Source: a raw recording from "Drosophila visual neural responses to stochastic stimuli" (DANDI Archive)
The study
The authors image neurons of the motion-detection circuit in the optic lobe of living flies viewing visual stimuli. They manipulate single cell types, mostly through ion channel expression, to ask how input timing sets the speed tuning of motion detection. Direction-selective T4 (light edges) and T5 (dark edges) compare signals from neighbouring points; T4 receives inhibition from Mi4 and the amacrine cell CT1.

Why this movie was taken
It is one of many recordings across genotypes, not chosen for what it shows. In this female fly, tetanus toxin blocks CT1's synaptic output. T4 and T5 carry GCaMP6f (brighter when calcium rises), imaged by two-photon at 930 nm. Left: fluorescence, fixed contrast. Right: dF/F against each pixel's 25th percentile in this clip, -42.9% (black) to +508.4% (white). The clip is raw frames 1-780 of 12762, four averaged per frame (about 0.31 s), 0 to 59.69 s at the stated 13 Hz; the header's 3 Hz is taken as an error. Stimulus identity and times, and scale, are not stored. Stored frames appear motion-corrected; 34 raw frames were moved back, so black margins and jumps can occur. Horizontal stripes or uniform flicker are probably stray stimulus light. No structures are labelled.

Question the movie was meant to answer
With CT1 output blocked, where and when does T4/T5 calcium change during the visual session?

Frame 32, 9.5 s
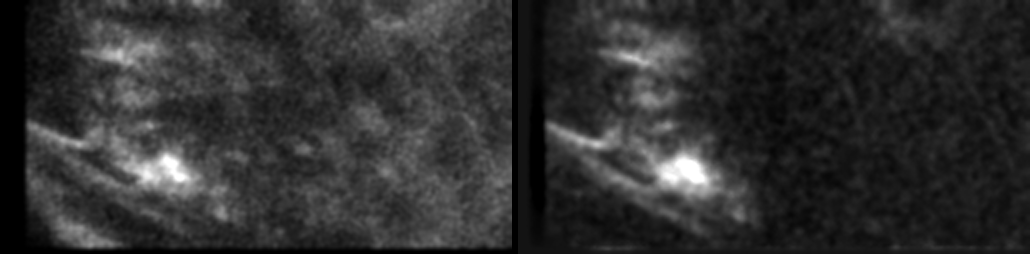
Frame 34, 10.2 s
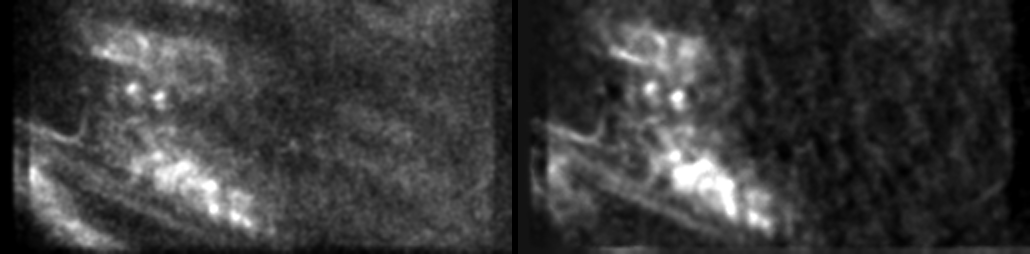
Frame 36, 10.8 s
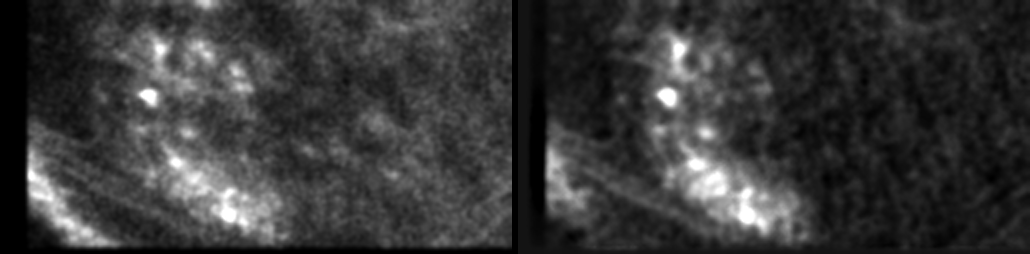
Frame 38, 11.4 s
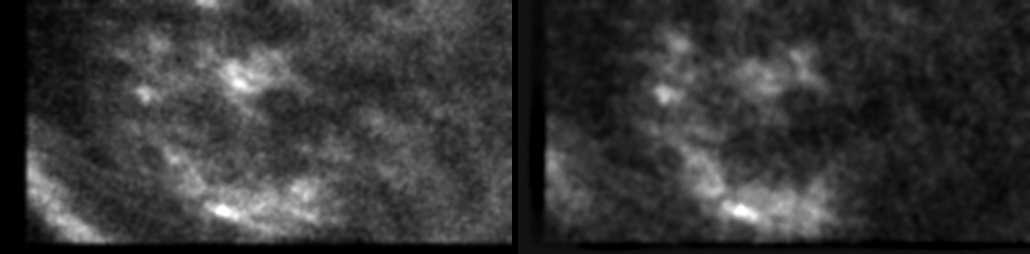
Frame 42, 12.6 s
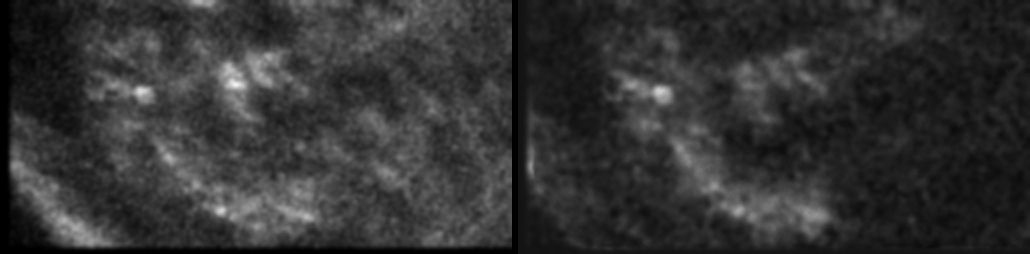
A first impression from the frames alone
The same compact T4/T5 site responds strongly in both opposite sweeps and again in the third response. Seen: a compact site at about the same tissue position is among the brightest at 10.8 s (about 520%) while activity advances away from the corner tissue. It is bright again at 36.0 to 36.3 s (about 430%) while activity moves toward it, and at 59.7 s (about 210%). Established: one T4 or T5 terminal should respond much more to one direction and one contrast. Inference: either terminals of different subtypes overlap within one optical spot, the two sweeps were not opposite motions, or direction selectivity is weakened where CT1 output is blocked. The last would bear directly on the study's question. This clip has no control and cannot choose between them.

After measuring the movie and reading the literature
One motion-detector spot lights up in three responses
In one fly whose CT1 neuron was silenced, one tiny spot of motion-detector tissue lit up strongly in all three of the clip's large responses there; what the fly saw is not stored, so this may be several differently tuned cells blurred into one spot rather than a cell that has lost its sense of direction.

The decisive tests could not be run: the stimulus log, the subtype of the labelled processes and the unclipped raw frames are not available. What follows is one site in one fly.

The observation holds in 3 of 3 named events. Registered on distant structure, the spot peaks at the same place in each, within about one raw pixel, and reaches 531%, 531% and 459% against a quiet SD of 12%. The first two peaks are clipped, so the equality at the centre is not a measurement. Unclipped rings around it still show both responses, 243 against 316% at 10-13 px; the summed response, however, is clearly larger in episode 1 (52.7 against 31.4). The reader's refutation by separate sites is not met in the plane; a small depth change before episode 1 remains possible.

T4 answers brightening and T5 dimming edges. In three other flies stray screen light rises near 8 and 32 s, begins a third rise near 56 s, and falls near 20-26 and 44-50 s. If this fly saw the same timetable, the spot answered three brightening phases and nearly ignored two dimming phases (31% and 27%), as T4 would. My test of that timetable in this fly was suggestive only (shift-rank 0.062).

Opposite sweeps are not established either. Order of activation reverses in the lower band (+0.77 to -0.56) but hardly in the upper band that holds the spot (+0.55 to -0.15). It reverses clearly in 3 of 5 other flies and not in 2.

Does this show weaker direction selectivity after CT1 block? No. Tuning changes within 18-20 enlarged pixels of the spot (left 214/531%, right 376/111%), all subtypes are labelled, and adjacent lobula plate layers carry opposite directions (PMC7069908). Blur of differently tuned processes is the best explanation, about 58%. Only 3 of 47 strong sites in this fly are balanced, though 14% of responsive pixels are. Balanced sites also occur in all 5 other movies, including both controls. Equal-area overlap is 0.49, 0.22 and 0.17 in CT1-blocked flies and 0.02 and 0.20 in controls: a faint hint, with overlapping ranges and different planes.

The nearest opened paper, PMC13211874, shows that blocking inhibitory C2 and C3 raises null-direction responses in T4/T5. A CT1 effect would be a new case of that kind, and this clip does not demonstrate it. The source paper could not be opened; its abstract speaks of speed tuning. The stimulus log, unclipped frames and single-subtype labelling would decide.

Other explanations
1. Weakened direction selectivity of single T4 cells through CT1 block, about 17%. For: overlap of the top 6% pixels of phases 1 and 2 is 0.49 (main), 0.22, 0.17 in CT1-TNT; 0.02, 0.20 in controls; 0.03 in Mi1-slo. CT1 is a null-side input to T4 (PMC7069908). Against: ranges overlap; 3 versus 2 flies in different planes; at top 3%, other2 (0.07) is below control other6 (0.12); median site index 0.57, 0.54, 0.72 versus controls 0.72, 0.63.
2. The sweeps were not opposite, or two stimuli differed in another way, about 20%. For: upper band, which holds the site, x versus onset +0.55 then only -0.15; a planar onset fit in episode 2 explains 6%; rho of onsets -0.34 in this fly; only 3 of 5 other flies reverse clearly (-0.64, -0.80, -0.90; other5 -0.12, other3 +0.29). Against: lower band +0.77 then -0.56.
3. Separate sites merged by motion, registration or a depth change, about 4%. Against: at most about 1 raw px in-plane; depth not excluded.
4. Stray light, clipping or averaging made the events, about 1%. Against: local spot, unclipped rings show both events.

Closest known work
Nearest: PMC13211874 (opened in passages). Blocking GABAergic C2 and C3 lowers T4/T5 direction selectivity and raises null-direction responses in single-terminal ROIs. Same: inhibitory input blocked, two-photon T4/T5 calcium. Different: other cells, known stimuli, controls. It names CT1 as a suggested source of null suppression. What is left as new: only one spot in one CT1-TNT fly, with direction unverified.
PMC5582866 (opened in passages): null suppression in all T4/T5 subtypes, layer selectivity about 0.8 without block.
PMC7069908 (opened in passages): CT1 on the T4 null side; adjacent lobula plate layers carry opposite directions.
PMC5047565 (opened in passages): regions activated by diagonal motion overlap those for cardinal motion; no block.
PMC8371135 (opened in passages): CT1 gives ON information to T5; no matching T4 result in the passages read.

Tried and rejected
Phase correlation failed at frames 33-35 and was replaced by bounded template matching. Overlap at a fixed 100% threshold looked genotype-dependent (0.86, 0.86 versus 0.30, 0.40), but the third CT1-TNT fly gave 0.24 and brighter responses inflate it; equal-area maps shrink the gap. The shared timetable: stray light rises near 8 and 32 s (again from about 56 s) and falls near 20-26 and 44-50 s in other4, other5, other6, but cannot be timed in the main movie. Testing it on activity, the main movie's activity is higher inside the brightening windows only at shift-rank 0.062, and its correlation with those flies is 0.32 at zero lag and 0.54 at -1.5 s: not confirmed. other3 does not follow the time course (rank 0.26, r 0.14).

Could processing have produced it? Four-frame averaging blurs motion within 0.31 s and, with 1 px smoothing, can merge neighbours; a single plane adds depth blur. These favour mixing and cannot create three events at one place. The per-pixel baseline and clipping distort amplitudes. The excerpt ends during the third response (two frames), so its peak and sweep direction are unknown.

